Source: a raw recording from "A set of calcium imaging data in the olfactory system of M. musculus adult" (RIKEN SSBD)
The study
The collection uses in vivo two-photon GCaMP imaging of the adult mouse olfactory system, from sensory neurons to mitral/tufted (M/T) cells, to compare activity during nasal airflow and during odors at several dilutions. Most recordings are narrow strips scanned at about 28 Hz to follow single sniff cycles.

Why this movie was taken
It is one benzaldehyde trial (1:100, read from the file label) in a living, tracheotomized mouse with artificial sniffing, inferred as one cycle per 0.6 s. GCaMP3 reports calcium in M/T cells, inferred to be dendrites in glomeruli. Both panels show the same 175 x 24 µm strip, 0.66 µm per pixel. Top: fluorescence in gray. Bottom: dF/F against the mean of 48-53 s, blurred by 4 µm; black no change, red +30%, yellow +80%, white +150% or more, blue -25%, cyan -50%. There are 248 frames 0.113 s apart, each the mean of 4 scans, covering 48.0-75.8 s of an 81 s recording. Odor lasts 12 s; its onset, about 55 s, is inferred from other trials, not recorded. There is no breathing trace and no motion or bleaching correction.

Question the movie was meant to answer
Does calcium in this strip change around the odor period or with the sniff cycle and, if so, where, when and in which direction?

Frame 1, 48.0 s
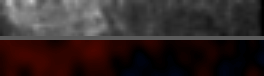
The strip crosses the input layer of a living mouse's olfactory bulb, where mitral and tufted (M/T) cells probably spread their apical dendritic tufts inside glomeruli. In the mouse bulb generally, sensory axons carrying the same odorant receptor converge on a glomerulus and release glutamate onto these tufts, while periglomerular and other local interneurons inhibit both partners. The tufts' calcium, reported by GCaMP3, therefore reflects excitation minus inhibition and can rise or fall. Airflow alone can drive some sensory neurons, partly through their mechanical sensitivity, so artificial sniffing may pace M/T activity even without odor. Benzaldehyde will test whether odor adds to, suppresses or reshapes that activity.

One densely labelled, mottled neuropil domain, about 70 µm across within the strip, ends at a fairly sharp border, as expected of a glomerulus packed with tufts. The tissue beyond it is dimmer, from sparser dendrites, weaker expression or lower resting calcium.

The system is still in its inferred pre-odor state. The presumed glomerulus sits about 5% above its own baseline average, locally near 8%, while its neighbour lies near zero. That excess could be one phase of a sniff-locked rhythm, spontaneous activity or slow drift; a single frame cannot separate them.

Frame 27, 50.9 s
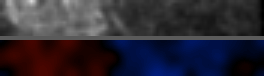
The M/T tufts in both territories are already pulsing at the sniff rate before the inferred odor onset. In the presumed glomerulus, calcium peaks near 48.5, 49.1, 49.7, 50.3 and 50.9 s, about 0.6 s apart, swinging roughly 5% either side of baseline. The dimmer neighbour pulses at the same period but more weakly, about 3-4% either side, and its peaks lead those of the glomerulus by 0.1-0.2 s. It is therefore often low when the glomerulus is high, as at 50.9 s.

The period matches the artificial sniff, so airflow probably drives sensory axons rhythmically and they pass the rhythm to the tufts. In mice without odor, airflow does entrain sensory neurons and M/T cells, partly through mechanical sensitivity (PMC7378796). The difference in timing could arise from receptors that respond at different moments of the sniff, or from local inhibition that delays one glomerulus. A steady drift or a uniform brightness change would not give two offset rhythms. A thin oblique process, probably a dendrite, borders the glomerulus throughout.

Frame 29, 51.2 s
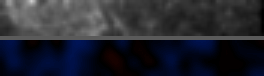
The presumed glomerulus loses its calcium excess within about a quarter of a second, still before the inferred odor onset. Its tufts go from about 6% above baseline at 50.9 s to zero at 51.0 s, then about 4% below at 51.2 s. The fall spans most of the domain, so its tufts probably share a waning input. It takes less than half of a 0.6 s cycle and repeats the falls of earlier cycles, so it is the descending limb of the sniff-paced rhythm. The swing is small, so GCaMP3's decay over a few tenths of a second can carry it.

The dimmer neighbour stays about 5% low until 51.0 s, then returns close to baseline as the glomerulus dips. The two territories peak at different sniff phases, as M/T cells do in other recordings, which is how timing within a sniff could distinguish their inputs.

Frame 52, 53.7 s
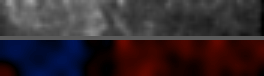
Before the inferred odor onset, M/T calcium keeps cycling once per 0.6 s sniff in both territories, with the neighbour ahead by about a third of a cycle. The presumed glomerulus peaks near 52.2 and 52.7 s at about 5% above baseline, with lows of 5-7% below near 51.8, 52.4, 53.1 and 53.6 s. The neighbour dips by 2-4% at 51.6 and near 52.2-52.3 s, and is 4-6% up at 52.5 and 53.7 s. The offset puts the two near opposite signs at many moments, but they are not exact mirror images.

Airflow probably paces both. The glomeruli could receive differently timed sensory input, since sensory neurons and M/T cells lock to different phases of the sniff in other recordings (PMC7378796), or local interneurons could delay one of them. Each territory changes almost in unison and the timing switches sharply at their border, as expected of two glomeruli with separate inputs. A shared movement of the tissue would less readily produce that pattern.

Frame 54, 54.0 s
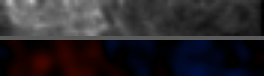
The two territories swing through the next part of their sniff cycle within about a quarter of a second, still before the inferred odor onset. Calcium in the presumed glomerulus's tufts climbs from about 5% below baseline at 53.7 s to slightly above it at 53.9 s and about 4% above by 54.0 s. The neighbour falls from about +6% to 1-2% below baseline. The rhythm seen since the start therefore continues without change, which strengthens the case that airflow paces it.

The exchange is not a perfect mirror: at 53.9 s the neighbour is still slightly raised although the glomerulus has recovered. The neighbour peaks earlier in the sniff, so the two overlap briefly. Differently timed sensory input or inhibition could produce that offset. The dim tissue on the glomerulus's far flank changes little in step with either territory, so the swing belongs mainly to the two labelled domains.

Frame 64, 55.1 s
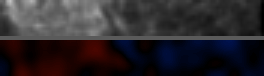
The presumed glomerulus continues its sniff cycle: its calcium signal peaks at 54.0, 54.5 and 55.1 s, with lows near 54.2 and 54.9 s, so the period is close to the inferred 0.6 s sniff. The 54.5 s peak averages about 10% above baseline, but the next is back to about 4%, so no odor response stands out yet around the inferred onset. The neighbour dips by 2-3% at each peak and is at or slightly above baseline in between.

Sniff-paced sensory input probably drives this rhythm. A tracheotomized mouse also breathes through its trachea, which could move the brain, but the cycle has kept a clock-like 0.60 s period since the start, as expected of a pump-driven sniff rather than free breathing. The tissue shows no lateral movement at this rhythm. At 54.9 s the tufts nearest the neighbour stay near baseline while those on the far side sink about 4%, so the domain does not always change uniformly.

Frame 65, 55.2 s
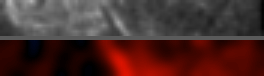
M/T calcium is starting to rise beside the presumed glomerulus, close to the inferred odor onset. In about 0.1 s the dimmer neighbour goes from 2% below baseline to about 11% above, from 6% to 20% across the territory. The oblique bordering process, probably a dendrite, brightens most. Meanwhile the glomerulus eases from its sniff-cycle peak to near baseline.

The neighbour's turn upward is expected at this point of its rhythm, but it is nearly twice its largest earlier high of about 6% and involves the whole territory. Benzaldehyde is therefore probably adding sensory input to the neighbour's dendrites, and GCaMP3 can begin rising this quickly after a burst of spikes. The tissue does not shift sideways at this moment, so movement is a weaker explanation, although a change in depth alone cannot be excluded from one frame. A real odor response should persist or build over the next sniffs.

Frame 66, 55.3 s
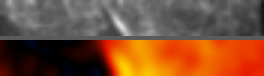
The neighbour's M/T dendrites now show a strong calcium rise, probably the first benzaldehyde response. In about 0.1 s the whole territory climbs from 10-20% to roughly 35-70% above baseline, highest along the bordering process and the tissue just beside it. This is several times its earlier rhythmic highs, while the presumed glomerulus stays near baseline. Movement in depth may still add to the change, especially at the sharpened process, but is unlikely to explain so large and widespread a rise.

The abrupt, shared onset suggests that sensory axons deliver a synchronous burst of glutamate, probably as a sniff carries odor to their receptors. The sharp border fits glomerular selectivity: the neighbour is probably a second glomerulus whose receptor responds to benzaldehyde, and the process probably belongs to its cells. Its raw signal now approaches that of the first domain, so low resting calcium explains much of its earlier dimness. Whether the response persists across sniffs remains open.

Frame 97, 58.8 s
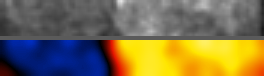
The neighbour's M/T dendrites hold a strong, sniff-modulated calcium response, as expected if benzaldehyde keeps driving that glomerulus. Its average reaches about 120% above baseline at 56.1 and 56.7 s, then pulses once per 0.6 s sniff between peaks and troughs that lie some 25-30 percentage points apart. By 58.5 s the peaks have eased only to about 110% and the troughs to about 80%. Sensory adaptation, presynaptic inhibition of the axons or growing local inhibition could cause this slow decline.

The presumed glomerulus moves the opposite way: its tufts slide below baseline from about 55.7 s and settle 10-12% below from 57.0 s, and their sniff rhythm nearly disappears. Benzaldehyde could recruit interneurons linking the glomeruli, or reduce this glomerulus's own airflow-driven sensory input. Dual imaging elsewhere found M/T suppression nearly always paired with reduced glutamate (PMC8059884), so the cause stays open.

The bordering process flares to about four times its baseline brightness near 56 s, fades by 58 s and then no longer stands out beside the bright neighbour. The neighbour's landmarks stay in place and repeat trials show the same sequence, so this cell probably responds only briefly; drift in depth is a less likely cause.

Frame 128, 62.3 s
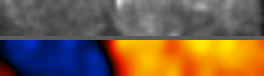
The neighbour's M/T response slowly weakens while benzaldehyde is inferred to be still present, so the pathway is probably adapting to a continuing stimulus. Each sniff still produces a clear pulse about 0.6 s after the last, but the peaks fall from about 110% above baseline near 58.5 s to about 85% by 62.1 s, and the troughs from about 80% to 60%. The low level at 62.3 s is one of these troughs. Because peaks and troughs sink together, the sensory drive itself probably declines while each sniff renews it. Adaptation of the sensory neurons is a good candidate, since habituation of M/T glomerular responses to long odor exposure largely reflects reduced peripheral input (PMC4585128). Presynaptic inhibition of the axons could add to it. The loss is mildly uneven, with the middle of the territory lowest.

The presumed glomerulus stays about 9-14% below baseline throughout, with almost no sniff rhythm. If the neighbour alone drove this suppression, it might be expected to ease as the neighbour weakens. Inhibition recruited by other glomeruli, or a lasting loss of its own sensory input, could sustain it.

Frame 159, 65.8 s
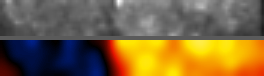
The presumed glomerulus escapes much of its suppression while benzaldehyde is inferred to be still present and the neighbour is still strongly driven. Its tufts rise slowly from about 12% below baseline at 62.3 s to 7% below near 64 s and about 5% below by 65.5-65.8 s. The neighbour's M/T dendrites do not recover alongside it: their sniff pulses peak at about 80-85% above baseline and dip to 54-60% throughout, sagging slightly by 65.8 s. Adaptation has slowed, so the response is close to a sniff-modulated plateau.

The small loss of drive in the neighbour could lessen any inhibition it sends to the glomerulus, but that loss is modest beside the glomerulus's recovery. Fatiguing inhibition, or recovery of the glomerulus's own sensory input, fits at least as well. The movie reports only M/T calcium and cannot separate these. The bordering process still does not stand out from the bright neighbour.

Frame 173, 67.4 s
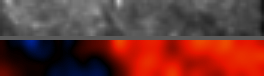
The neighbour's M/T dendrites lose their benzaldehyde drive in this interval. Their calcium peaks at about 75-78% above baseline near 65.7, 66.2 and 66.9 s, with troughs near 51-55% at 65.9 and 66.6 s, so each sniff probably still renews sensory input. From the 66.9 s peak, calcium falls without pause, passes below every earlier trough by 67.25 s and reaches about 30% by 67.4 s. The peak due around 67.4-67.5 s does not come. The fall begins about 12 s after the response began, matching the inferred odor duration, and the remaining signal probably combines GCaMP3 decay with residual activity.

The presumed glomerulus is still 6-9% below baseline at 66.0 and 66.6 s, but climbs through zero at 66.9 s and reaches about 6% above at 67.1 s, then settles near zero. Its suppression therefore lifts about as the neighbour's last pulse ends. Either inhibition recruited by the odor is waning, or its own sensory input is returning.

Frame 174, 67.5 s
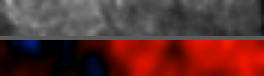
The neighbour's M/T dendrites keep losing calcium, as expected if benzaldehyde's sensory drive has stopped and the cells are clearing what entered earlier. In about 0.1 s the territory falls from roughly 30% above baseline to 22%. A loss of about a quarter fits a decay time of a few tenths of a second, in the range of GCaMP3's own decay, so active inhibition is not needed to explain it. No new sniff-paced rise appears although one is due at about this moment, which supports the response's end.

The decline is uneven: one patch in mid-territory sinks from about +20% to near +12%, while its flanks stay higher. This patch also carried the weakest response during the odor, so its dendrites probably had less calcium to clear.

The presumed glomerulus stays near baseline, with its below-baseline patches shrinking slightly. This fits lifting suppression, but the change is no larger than its usual sniff-cycle swings.

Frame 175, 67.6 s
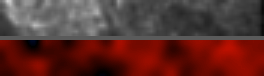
The two territories move in opposite directions as the benzaldehyde response fades: the presumed glomerulus begins a new sniff-paced rise while the neighbour clears calcium. In about 0.1 s the glomerulus's M/T tufts go from baseline to about 9% above, from 2% to 15% across the domain. This rise comes about one sniff after the one at 67.1 s, so the rhythm that was almost absent during the odor is returning. Suppression has therefore lifted. The level already equals a strong pre-odor peak, and a rising limb cannot show whether it will stop there.

The neighbour's dendrites fall from about 22% to 15% above baseline. The steady decay and absent new rise fit lost sensory drive; the next peak would be due near 68.0 s. The low mid-territory patch changes less as its surroundings approach it.

The dim tissue on the glomerulus's far flank rises slightly too, probably from faint labelled processes or scattered light.

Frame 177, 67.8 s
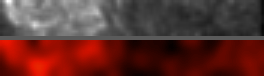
The presumed glomerulus's M/T tufts overshoot baseline as the benzaldehyde response fades next door, suggesting a rebound or an odor-off response. Their calcium jumps from about 9% to 23% above baseline at 67.7 s, locally above 30%, and mostly holds at 67.8 s. This is more than twice the largest pre-odor peak.

Release from odor-evoked inhibition could let the tufts respond more strongly to the current sniff, and rebound firing or an odor-off sensory input could add to this. Off-responses do occur in mouse glomeruli and juxtaglomerular neurons but are rare (PMC3578271). The brightest rim and spots gain with the rest of the domain, as active labelled tufts should, and a simple return to an earlier depth would restore baseline, not exceed it. The next sniffs will show whether the overshoot lasts.

The neighbour's dendrites decay from about 15% to 8% above baseline, with the far end near 13%, consistent with continued calcium clearance and lost drive.

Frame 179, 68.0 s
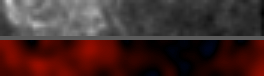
The presumed glomerulus's raised calcium dips with the sniff cycle, as its M/T tufts pause between bursts of input. Calcium falls from about 21% above baseline to 14% at 67.9 s and 11% by 68.0 s. A trough is due at this sniff phase, and losing about half in a quarter of a second fits GCaMP3 decay once input wanes. The dip stops above baseline, at the level of the strongest pre-odor peak, so the tufts have not returned to their earlier state. One peak and one trough cannot yet show whether the rise will last.

The neighbour's dendrites sink from about 8% above baseline to 2%, with small patches at zero, although the tissue at its far end stays around +9%. The pulse due near 68.0 s does not appear. A second missed peak makes the loss of benzaldehyde drive much more secure.

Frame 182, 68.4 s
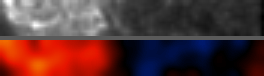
The presumed glomerulus's M/T tufts produce a second, larger sniff-paced rise after the inferred end of benzaldehyde, so the overshoot is building. Their calcium climbs from about 11% above baseline at 68.0 s to 18% at 68.1 s and 30% by 68.4 s, exceeding 40% at the bright rim. This follows the 67.7 s peak by about one sniff. Sniff-paced input probably now meets less inhibition, or drives cells made more excitable by the earlier suppression; a delayed odor-off sensory input is also possible.

The neighbour's dendrites slip from just above baseline to about 2% below, with patches near 8% below, except at the far end. They show no pulse of their own in this sniff. Lost airflow-driven input, lingering inhibition or adapted sensory axons could explain this. The glomerular rise is several times the earlier swings and spans the labelled domain, so a shift of the tissue is a poor explanation for it.

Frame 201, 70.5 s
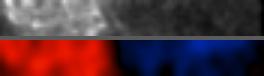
The presumed glomerulus's M/T tufts now hold a sustained rise after benzaldehyde, with sniff-rate pulses on top. Calcium reaches about 30% above baseline at 68.4 s and about 40% at 68.9, 69.5 and 70.1 s, and dips to 18-27% between. Even the dips exceed the pre-odor peaks. The pulses fall at the moments that the pre-odor rhythm predicts, so the same sniff clock still paces the glomerulus, but each sniff now evokes a larger swing of about 8% either side. GCaMP3 decay cannot hold such a level for two seconds, so the cells are probably still firing more. Lifted inhibition, rebound excitability or prolonged odor-off sensory input could each explain this.

The neighbour's dendrites stay about 5-6% below baseline and lose their sniff rhythm: the earlier swing of 3% either side has shrunk to about 0.3%. Their new level is close to the troughs of that rhythm, so the undershoot probably means that airflow no longer drives them. Adapted sensory axons, or inhibition that outlasts the odor, could silence them. A rhythm that vanishes here while it persists next door also makes tissue movement an unlikely source of the earlier swings.

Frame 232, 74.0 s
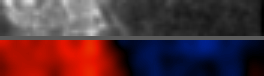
The presumed glomerulus's M/T tufts keep their raised calcium for another 3.5 s, so the post-odor state is a plateau lasting at least six seconds. Each sniff still drives a pulse: peaks near 70.7, 71.3, 71.9, 72.5, 73.1 and 73.7 s reach about 35-41% above baseline, and the troughs between them stay at 21-26%, with no decline. The tufts on the far side swing more than those nearest the neighbour, so they lie lower at troughs, about 20% against 28% at 73.3 s, but match or exceed them at several peaks. The cells within one glomerulus may therefore differ in how strongly each sniff drives or inhibits them.

The neighbour's dendrites remain about 5-8% below baseline with no visible sniff rhythm. Adapted sensory axons or lasting inhibition could hold them silent.

A brief rebound now seems a less complete explanation for the glomerulus. Prolonged odor-off input or a lasting release from inhibition fits better. The regular pulses argue against a steady depth offset as the main cause, though it could shift the level slightly.

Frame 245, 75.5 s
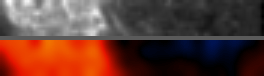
The presumed glomerulus's M/T tufts are still raised and still pulsing about eight seconds after their post-odor rise began, with no sign of decline. Calcium peaks at about 42% above baseline near 74.3, 74.9 and 75.5 s, dipping to about 26-27% in between. This spacing is the sniff period, so each sniff probably adds input to a sustained rise. Reduced inhibition or prolonged odor-off input could sustain it; bleaching would lower it instead.

The far-side tufts again swing most and match the border side at the peaks, so differences within the glomerulus lie mainly in the depth of sniff modulation.

The neighbour's dendrites begin to leave their undershoot. They climb from about 6% below baseline at 74.0-74.1 s to 2-5% below from 74.2 s, then reach baseline at 75.5 s. Such a return fits waning adaptation or inhibition, and bleaching or a fixed offset would not reverse in this way. The last step is abrupt, so the next moments must show whether it holds.

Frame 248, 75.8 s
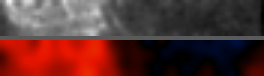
The presumed glomerulus's M/T tufts fall from a sniff-cycle peak toward its trough without leaving their raised state. Their calcium eases from about 40% above baseline at 75.5 s to 38% at 75.6 s, then drops most steeply to 28% at 75.7 s and stays near 27% by 75.8 s. A trough is due about half a 0.6 s sniff after the peak, and GCaMP3 decay between bursts of input could produce this fall.

The neighbour's dendrites hold at baseline on average through these last moments, with patches about 5% either side. The step up at 75.5 s has therefore lasted 0.3 s, as expected if the undershoot is ending some eight seconds after the odor response stopped. Recovering sensory axons or fading inhibition could restore them; no clear sniff rhythm can be judged in so short a time.

The recording closes with the glomerulus's post-odor rise unresolved, so whether renewed excitation or lifted inhibition sustains it remains open.

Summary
In the olfactory bulb, sensory axons excite M/T tufts within glomeruli while local interneurons inhibit them, so GCaMP3 calcium can rise or fall. The strip probably crosses two glomeruli. Before odor (48-55.1 s), both pulsed every 0.60 s: the densely labelled one by about 5% either side of baseline, its dim neighbour by about 3%, roughly 0.2 s earlier.

At 55.2-55.3 s the neighbour's calcium rose abruptly, probably as benzaldehyde recruited its sensory axons. Its sniff pulses peaked near 120% at 56.1-56.7 s and declined steadily, then more slowly, to about 75-85%, with troughs of 51-60%. The first glomerulus settled 10-12% below baseline from about 57 s and almost lost its rhythm, through interneuron inhibition or reduced sensory input.

After 66.9 s the neighbour's pulses stopped. Its calcium decayed to baseline by about 68.1 s, stayed 5-8% below without a sniff rhythm, and returned to baseline at 75.5-75.8 s. The first glomerulus rose from 67.7 s to a plateau pulsing between about 20% and 42%, which lasted to the end at 75.8 s.

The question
Yes: calcium changes around the odor period, in opposite directions in the two territories. The neighbour rises from 55.2-55.3 s and loses its response at 67.0-68.1 s. The dense glomerulus falls during the response, partly recovers from about 63 s, then rises above baseline from 67.7 s. Three repeat benzaldehyde trials show the same main sequence, but onset is inferred and these were not odor-free controls, so attribution to benzaldehyde itself is probable rather than proven.

Calcium also follows the sniff cycle. The neighbour swings about 3% either side before odor, 14% during it and almost nothing afterwards; the glomerulus swings 5%, then 1.5%, then 8%. The glomerulus keeps the same clock before and after odor. Because the neighbour's rhythm disappears while the glomerulus's continues, and no lateral movement follows it, the rhythm is probably neural. Without a breathing trace, its link to airflow remains inferred.

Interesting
1. The dense glomerulus outlasts the odor with raised, pulsing calcium for eight seconds (67.7-75.8 s). Rebound, lifted inhibition or odor-off sensory input could sustain it. I am confident of the rise, which recurs in the repeats, and unsure of the cause. Imaging sensory axons alongside M/T cells, blocking GABA receptors and varying odor duration would separate these.

2. The neighbour falls below baseline after its response and loses its sniff rhythm until about 75 s. It is probably cut off from airflow-driven input, by adapted axons or lasting inhibition. Confidence is good for the silence, because it recurs in the repeats and the level recovers, unlike bleaching; it is low for the cause. A second odor pulse, with sensory axons imaged, would test this.

3. Suppression of the dense glomerulus eased by 65.8 s while the neighbour remained active, and in one repeat the glomerulus rose well above baseline before the odor response ended. The neighbour's output alone may not set the suppression. Confidence is moderate, since the timing varies between trials. Glutamate imaging on the tufts, with local interneurons silenced, would test it.

